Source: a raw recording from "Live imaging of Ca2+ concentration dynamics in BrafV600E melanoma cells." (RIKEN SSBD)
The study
The authors ask what triggers Ca2+ transients in mouse tumour cells, used as a proxy for prostaglandin E2 secretion. They combine intravital two-photon imaging, wide-field imaging of cultured cells and whole-mouse bioluminescence of tumour promoter reporters.

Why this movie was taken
It is one of the whole-mouse recordings, made to compare reporter output between tumour genotypes. Anaesthetised mice, in two rows of four, bear subcutaneous BrafV600E melanomas expressing Akaluc luciferase from a Ca2+-responsive NFAT promoter. Gnaq-knockout tumours (day 4) are inferred to be paired with parental tumours on the opposite flank; which is which is not recorded, nor whether any mice had a drug. AkaLumine was injected intraperitoneally before imaging, at an unknown delay, so light reflects substrate delivery and clearance as well as reporter amount. Left: reflected light, grey. Right: bioluminescence of the same field, black through red and yellow to white. 31 frames, 70 s apart, 0 to 35.0 min; pixel size unknown. Contrast is fixed; cells are not resolved. Specks are camera noise; the brightest spots saturate, and black notches or streaks to their right are artefacts.

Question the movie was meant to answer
Does NFAT reporter light differ between the two tumours of each mouse, and how does it behave over the recording?

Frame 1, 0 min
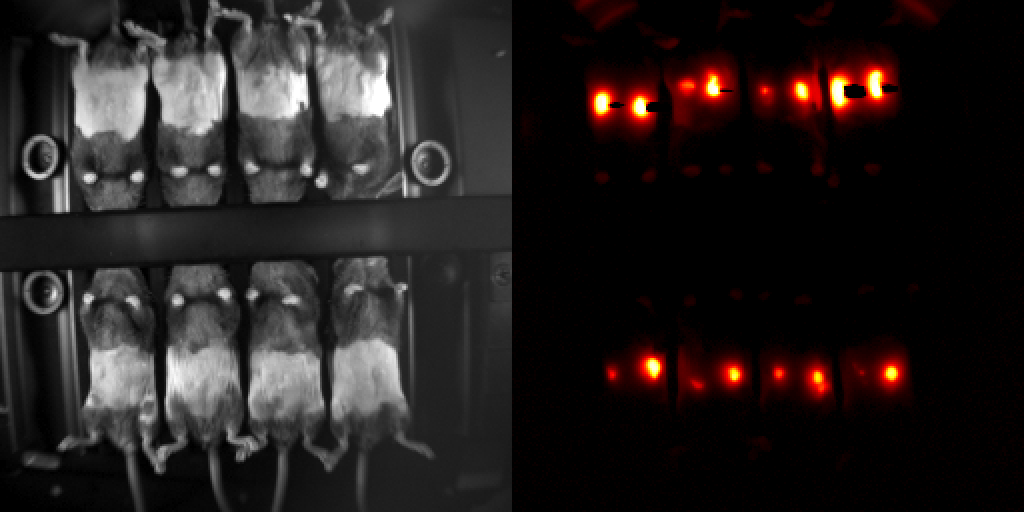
The melanoma cells in these eight anaesthetised mice carry a reporter that turns past Ca2+ signalling into light. In general, Gαq, encoded by Gnaq, couples surface receptors to phospholipase Cβ, and the resulting IP3 releases Ca2+ from the ER. Calcineurin then dephosphorylates NFAT, which enters the nucleus and here drives Akaluc. Akaluc oxidises AkaLumine using ATP and oxygen, giving red to near-infrared light that crosses tissue well. Losing Gnaq should weaken this route unless other Ca2+ sources compensate. Because transcription and enzyme turnover are slow, changes over 35 min will probably reflect substrate supply more than new NFAT activity.

The tumours are already emitting, so AkaLumine has reached them. Most mice show two foci on the shaved trunk, one per flank. Six mice are clearly asymmetric, one with a barely detectable weaker focus; in the first and last mice of the upper row, both tumours are bright, with saturation hiding any difference. Since the rows face each other head to head, the brighter tumour lies on opposite anatomical flanks in the two rows, so side alone cannot assign genotype. Tumour size, perfusion and depth could also create the asymmetry. The faint glow at ears and feet is probably scattered light or substrate background.

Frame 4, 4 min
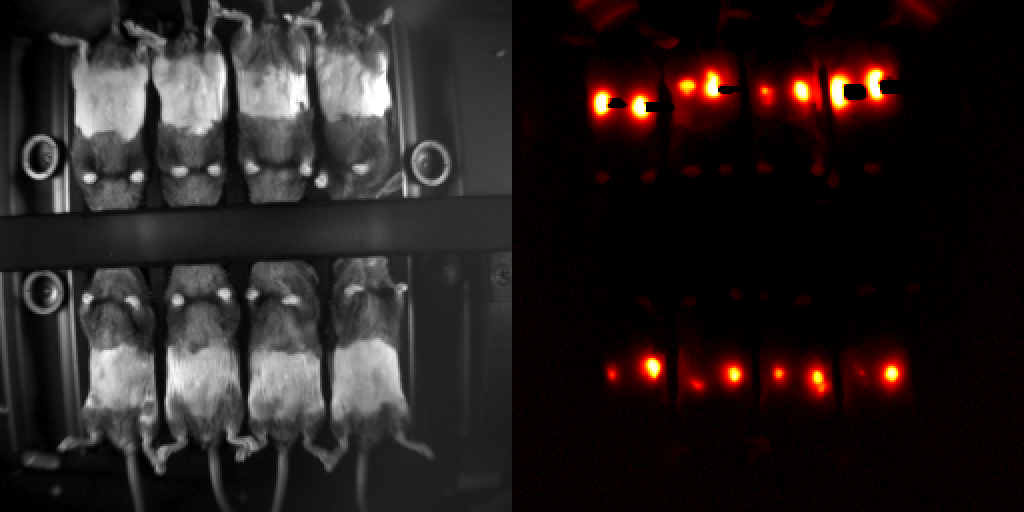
AkaLumine is still building up in tumours of both rows, most likely from the peritoneum, so the Akaluc already inside their cells is turning over more substrate. The upper-row gains are largest: the weaker tumours of the second and third mice more than double their light in 4 min. Their brighter partners and the tumours of the first and last mice sit at or near saturation, but the dimmer rims around those cores also brighten, by roughly 15 to 60%, and several readout artefacts lengthen. In the lower row the weaker tumours gain about 40 to 70% and three of the brighter ones about 25 to 35%; only the first mouse's brighter tumour is nearly flat, perhaps because its substrate supply is already close to its maximum.

A rise this quick, smooth and shared by almost every tumour fits delivery better than new NFAT-driven transcription, translation and enzyme accumulation, though these frames cannot separate the two. The side-to-side ranking holds wherever it can be read. Weaker tumours gain proportionally more than their partners, including in the second mouse, so the contrast between flanks depends on when it is read; this says nothing yet about Gnaq.

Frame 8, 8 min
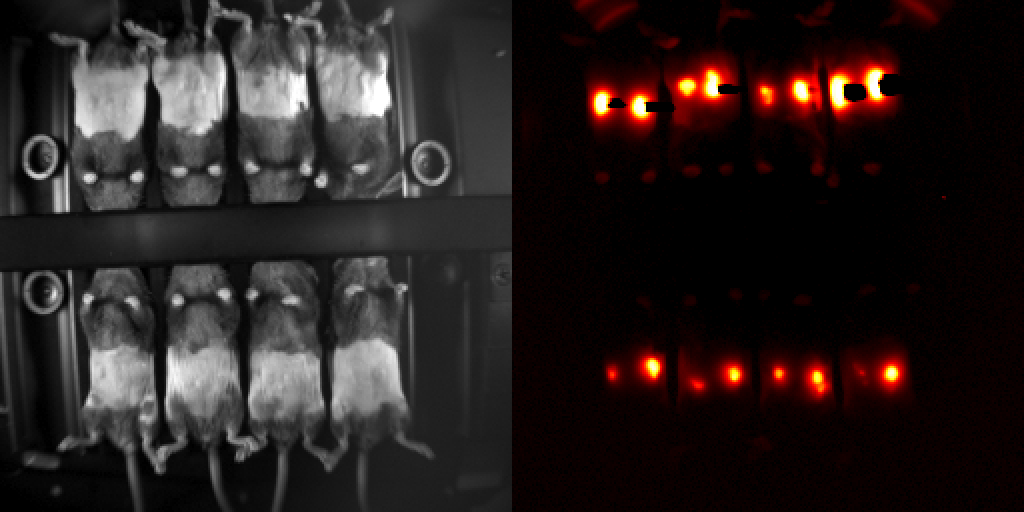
The weaker tumour of the third upper-row mouse keeps gaining light, up by about 80% since 4 min, probably because AkaLumine is still reaching Akaluc already inside its cells. The gain is uneven within the tumour: the headward part, only faint at 4 min, more than doubles while the tailward part gains about half. It is therefore truly lagging, not just crossing the visible threshold as the whole tumour brightens; poorer perfusion of a slightly separate cell cluster could delay its substrate.

The weaker tumour of the second mouse also rises, by about half, so its supply has not yet levelled off. The readable rims of the fourth mouse's saturated tumours brighten more modestly, in line with a larger readout artefact beside one of them. In the lower row the balance is turning. The brighter tumours of the first and second mice have passed their peak and are down by about 15%, those of the third and fourth are flat, and all four weaker partners are still slightly higher, as expected if loss of substrate begins to exceed delivery in some tumours before others.

Every readable left-right ranking persists, but the contrast in the first two lower-row mice is already shrinking, and it still cannot be assigned to Gnaq loss.

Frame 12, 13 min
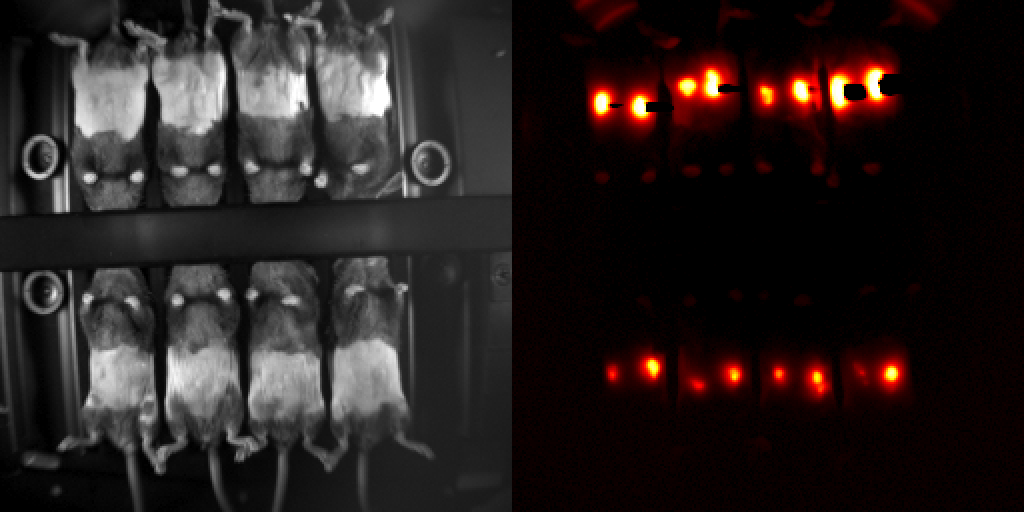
AkaLumine supply is now probably falling in the lower-row mice while it still builds in parts of the upper row. All four brighter lower-row tumours dim between 8 and 13 min, by about 25 to 30% in the first three mice and 12% in the last. The weaker tumours of the second and third mice dim too, and those of the first and last are near their maximum. Such a smooth, shared fall fits substrate clearance; a loss of reporter enzyme this quickly is less likely.

The weaker tumour of the third upper-row mouse is still climbing, by about a quarter. Most of that comes from its headward part, which begins to merge with the main focus as it catches up. The second mouse's weaker tumour gains only about 10% and is approaching a plateau. In the first upper-row mouse both tumours have passed their peak: the artefact beside one shrinks progressively from 8 to 13 min, and the readable rims of both dim by 5 to 10%, so the fall is not confined to one flank.

Every readable left-right ranking holds, but brighter and weaker partners no longer change in step. Supply can therefore alter the size of the asymmetry, whose link to Gnaq remains unassigned.

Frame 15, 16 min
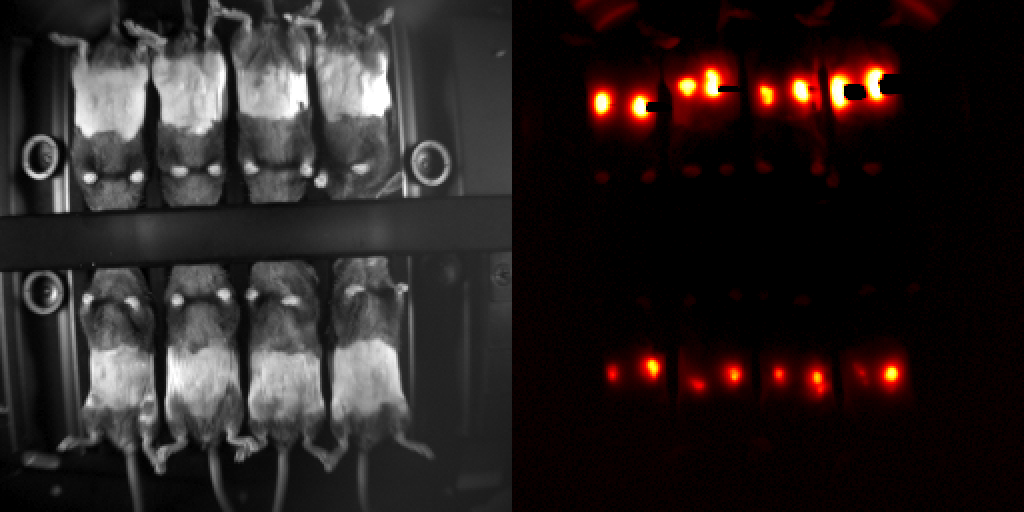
AkaLumine has probably begun to decline in the first upper-row mouse as a whole, so the Akaluc in both its tumours turns over less substrate. The artefact beside the tumour that seemed to ease more thins from 13 min and is gone by 16 min, the one beside the opposite tumour shortens slightly, and the readable rims of both dim further, by roughly 10% and 6%. A decline on both flanks argues against a purely local loss of substrate, oxygen or ATP, although the unequal speed suggests different perfusion. Both cores are still at or near saturation.

The second mouse's pair is at its plateau: the brighter tumour's artefact thins, but its rim and its weaker partner hold. The third mouse's weaker tumour still gains about 15%, its headward part now nearly as bright as the rest. In the fourth mouse one tumour's rim dims slightly while the other's holds. In the lower row the fall continues, with the brighter tumours down by another 20% or so in the first three mice and 13% in the last, and three of the weaker partners down by about 10 to 20%.

The readable left-right rankings persist, as expected if supply changes while each tumour's reporter amount stays roughly fixed. They still cannot be assigned to Gnaq.

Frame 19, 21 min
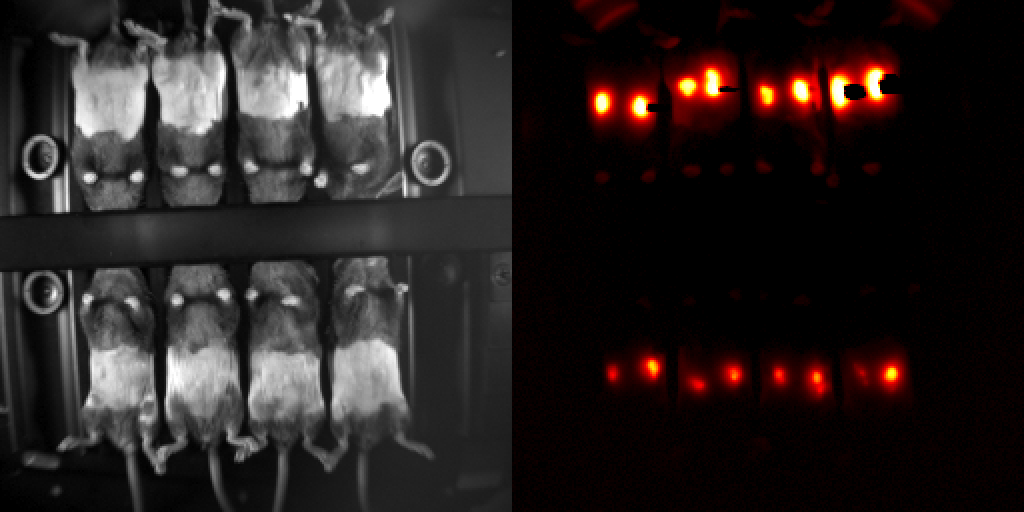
Substrate loss now clearly outpaces delivery in the lower-row mice. Their brighter tumours lose about another quarter of their light between 16 and 21 min in the first three mice and 18% in the last, while the weaker partners of the first and third lose some 10 to 20% and that of the second holds. If AkaLumine is clearing, the same Akaluc makes less light. A shift in blood flow or oxygen under anaesthesia is possible, but a smooth fall shared by four animals makes a change in one mouse an unlikely cause.

In the upper row, the first mouse continues its decline: the artefact beside its remaining affected tumour shortens, and the tumour that faded first is down by a further tenth, its bright core now smaller than its partner's. The second mouse's pair eases by only a few per cent. The third mouse's weaker tumour still creeps up by about 7%, close to its plateau. The fourth mouse's cores stay saturated, but the rim of one tumour dims slightly.

No ranking readable from the start changes. Stable tumour properties, such as reporter amount, viable cell number or depth, probably set its direction, whereas the unequal declines show that its size is not fixed. The role of Gnaq loss remains unresolved.

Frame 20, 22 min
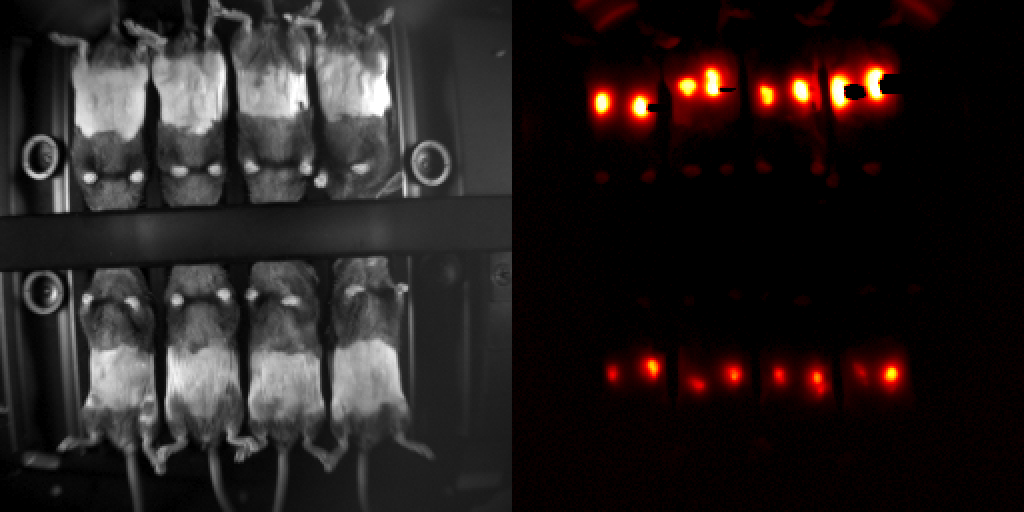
The lower-row melanomas keep losing light even over this single 70 s step, so AkaLumine loss still exceeds delivery there. All four brighter tumours dim by about 3 to 6%, each continuing the fall already under way, and three of their weaker partners also drop. One step alone would be hard to tell from flicker, but the same direction in four animals makes chance unlikely.

The upper row is closer to balance. The readable tumours of the second and third mice change by no more than a few per cent, and the artefact beside the first mouse's brighter tumour retreats only slightly, so there is no sign of a sudden fall in perfusion or oxygen. The mice keep the same posture, so a change in tumour position does not explain the dimming. Every readable left-right ranking stands. A reporter pool that is stable while its substrate clears would behave this way, but the step says nothing new about Gnaq.

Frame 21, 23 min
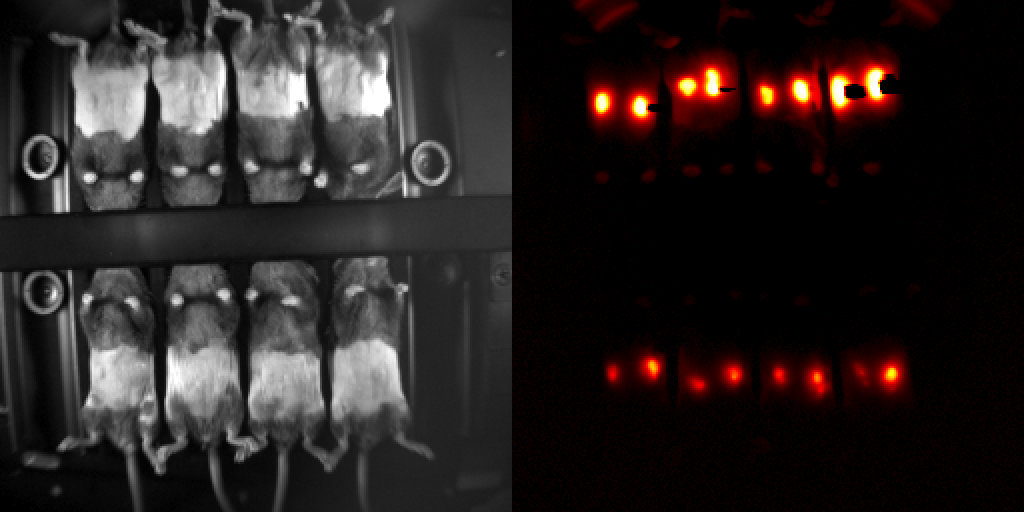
Substrate turnover in the lower-row melanomas falls again over this step: all four brighter tumours lose a further 4 to 7%, while their weaker partners, which flicker more, show no common change. The upper-row tumours stay close to their plateau, apart from the first mouse, whose fading tumour slips by about another 3%. Every readable left-right ranking stands.

This smooth behaviour does not mean that Ca2+ is quiet in the tumour cells. Individual Ca2+ transients typically last seconds to minutes, but each focus sums many cells, and the NFAT reporter smooths their activity further through slow enzyme synthesis and loss. Ongoing, unsynchronised transients could therefore coexist with slowly declining or steady light, with or without Gnaq. The mice do not visibly shift, so posture is unlikely to be hiding or causing the change.

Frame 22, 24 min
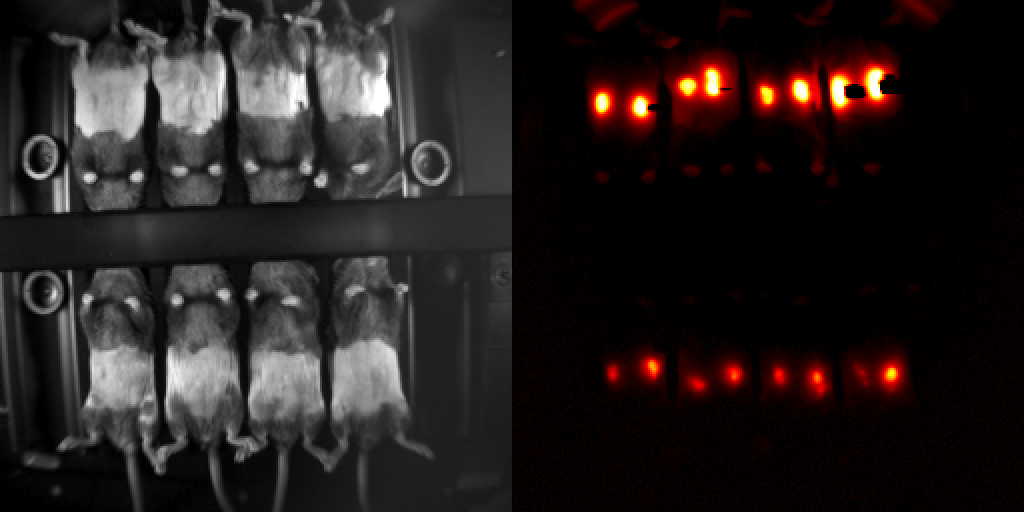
Substrate turnover continues to fall in the lower-row melanomas, whose four brighter tumours dim by about 6 to 11% in this step. The brighter tumour of the second upper-row mouse has also probably eased: the readout artefact beside it thins from 23 to 24 min, extending the trend first seen at 16 min. Its weaker partner is about 9% lower, but that only undoes a rise in the step before and is within its flicker.

Both tumours of a mouse draw AkaLumine from the same circulation, so a systemic fall should lower both. The artefact responds sharply around a saturation threshold, however, and can reveal a loss too small to confirm in a flickering partner. Slightly lower local perfusion or oxygen could also explain it.

The third and fourth upper-row mice do not change beyond flicker, and every readable left-right ranking stands. In the first mouse, the tumour that faded earlier now has a bright core about half the size of its partner's, so one side is readably brighter there too. The mice keep their posture, so movement is an unlikely cause. Such smooth dimming gives no evidence of altered NFAT activity or of a Gnaq effect.

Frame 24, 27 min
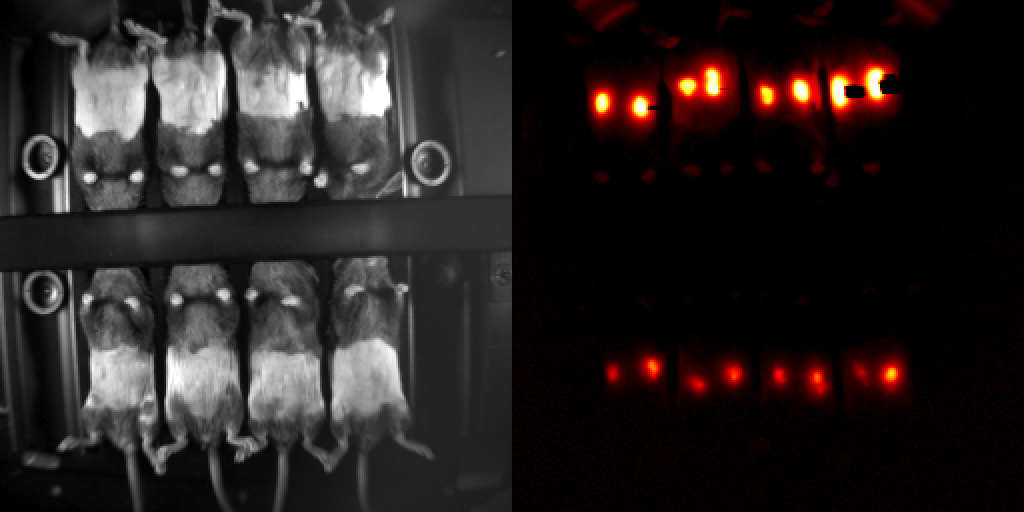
AkaLumine supply keeps falling in the lower-row mice, whose brighter tumours lose another 8 to 16% between 24 and 27 min. In the upper row the readout artefacts beside one tumour of the first mouse and the brighter tumour of the second become thinner, continuing their earlier trends, and the first mouse's faded tumour loses about 7%. The weaker tumours of the second and third mice stay within a few per cent. A fall is thus shared by most animals, though it is much slower in the upper row.

In other work, AkaLumine has a low Km with firefly luciferase and a serum half-life of about 40 min after intraperitoneal injection (PMC4911627). Tumour Akaluc that is nearly saturated could hold its output while substrate slowly clears, which may suit the upper row. The lower-row tumours fade faster than that half-life, so clearance may differ here, or perfusion, oxygen, ATP or product inhibition may add to it.

The mice remain still and every readable left-right ranking stands, as expected if each tumour's reporter pool is stable. Nothing here separates Gnaq loss from tumour size or depth.

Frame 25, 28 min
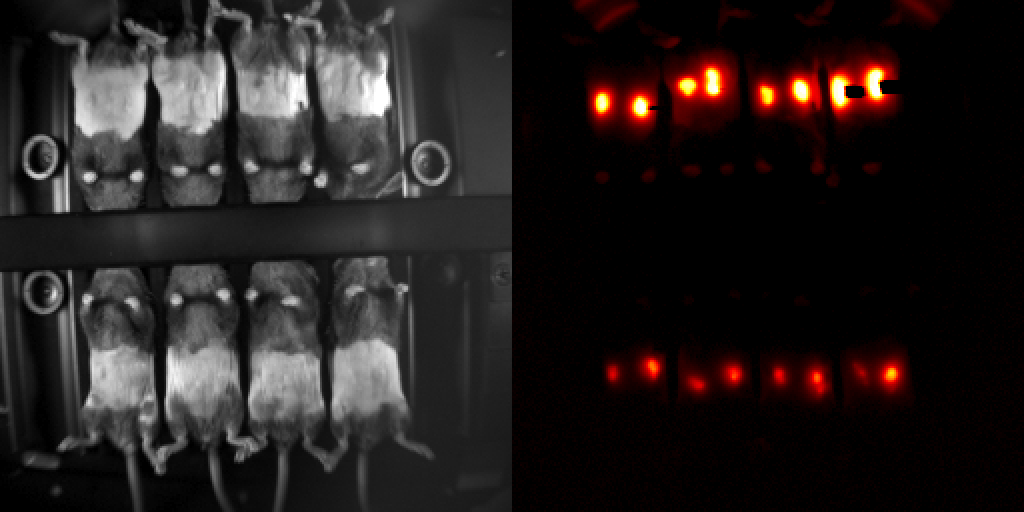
The lower-row melanomas lose a little more light over this 70 s step, about 4 to 6% in each of the four brighter tumours, so AkaLumine loss still exceeds delivery there. The upper-row tumours remain close to their plateau, and every readable left-right ranking stands.

In the fourth upper-row mouse, the readout artefact beside one saturated tumour loses its ragged edge and becomes slightly narrower, while its partner's stays about the same. That tumour may be starting to ease, as the first two mice seemed to earlier, perhaps as AkaLumine clears. However, a single step cannot separate a decline from fluctuation. The trace of artefact beside the second mouse's brighter tumour fades a little further, and the first mouse's changes little.

The animals' heads and trunks stay in place, so posture does not explain the dimming. Nothing here indicates altered NFAT activity or a Gnaq effect.

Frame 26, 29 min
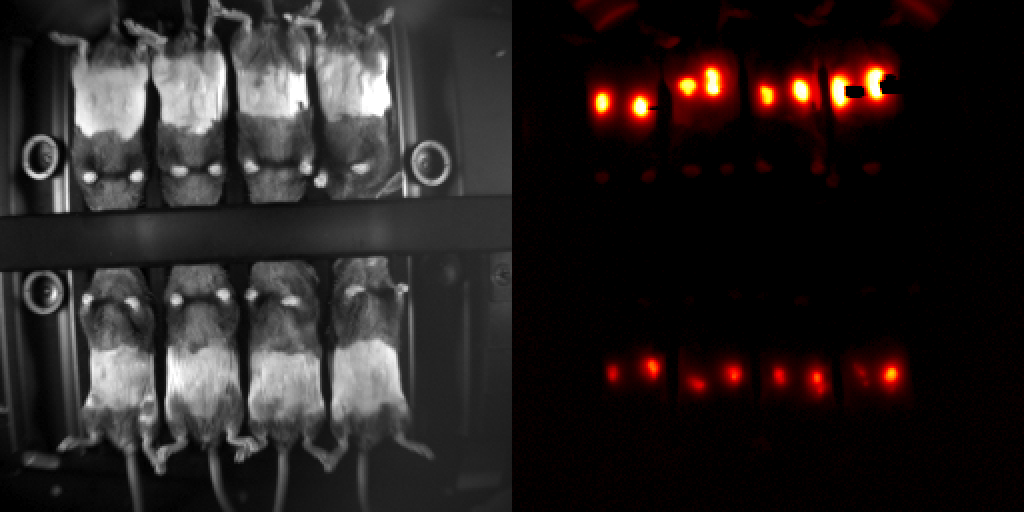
Light from the lower-row melanomas falls by a further 4 to 7% in each of the four brighter tumours, as continuing AkaLumine clearance would predict, while the upper row changes little. In the fourth upper-row mouse, the artefact beside one saturated tumour is ragged and broader again, so the narrowing at 28 min was more likely fluctuation around the saturation threshold. The first mouse's fading tumour loses about 5%.

The faintest focus, the weaker tumour of the last lower-row mouse, is about 20% dimmer, with a small tailward spot now standing apart from it. The whole focus changes together and far more than similarly faint tumours do, so photon noise is an unlikely cause. Breathing or a fold of skin partly covering this tumour is more plausible than a change in its cells' Akaluc activity, since its brighter partner only follows the common slow decline. All readable left-right rankings stand and the mice keep their overall posture. This step adds nothing about NFAT activity or Gnaq.

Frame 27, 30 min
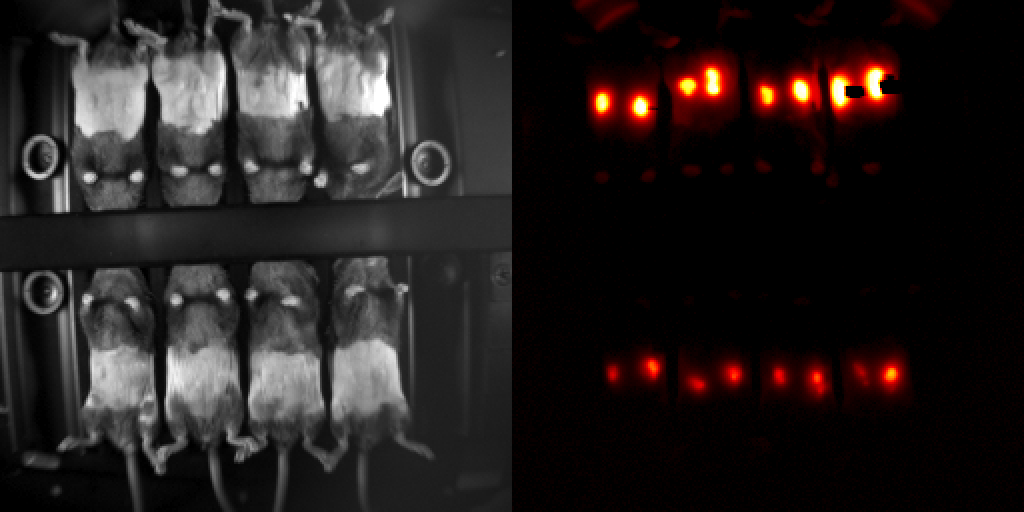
Substrate turnover eases slightly in most melanomas. In the first upper-row mouse, the readout artefact beside its one tumour that still had a clear streak shortens from 29 to 30 min, continuing the trend noted since 16 min, and the opposite tumour loses about 3%. Both tumours of the second mouse dim by about 6%, and the four brighter lower-row tumours by 3 to 5%. Slow AkaLumine clearance could explain a fall shared by so many tumours.

The weaker tumour of the last lower-row mouse regains more than it lost at 29 min, brightening by nearly half and becoming more continuous, while its partner keeps drifting down. A swing this large and reversible most likely comes from breathing or shifting skin over the tumour, not from a change in its cells.

The readable left-right rankings stand, and the mice's heads and trunks stay in place, so gross posture does not explain the slow decline. A stable reporter pool with less substrate fits it, but the effect of Gnaq loss remains unassigned.

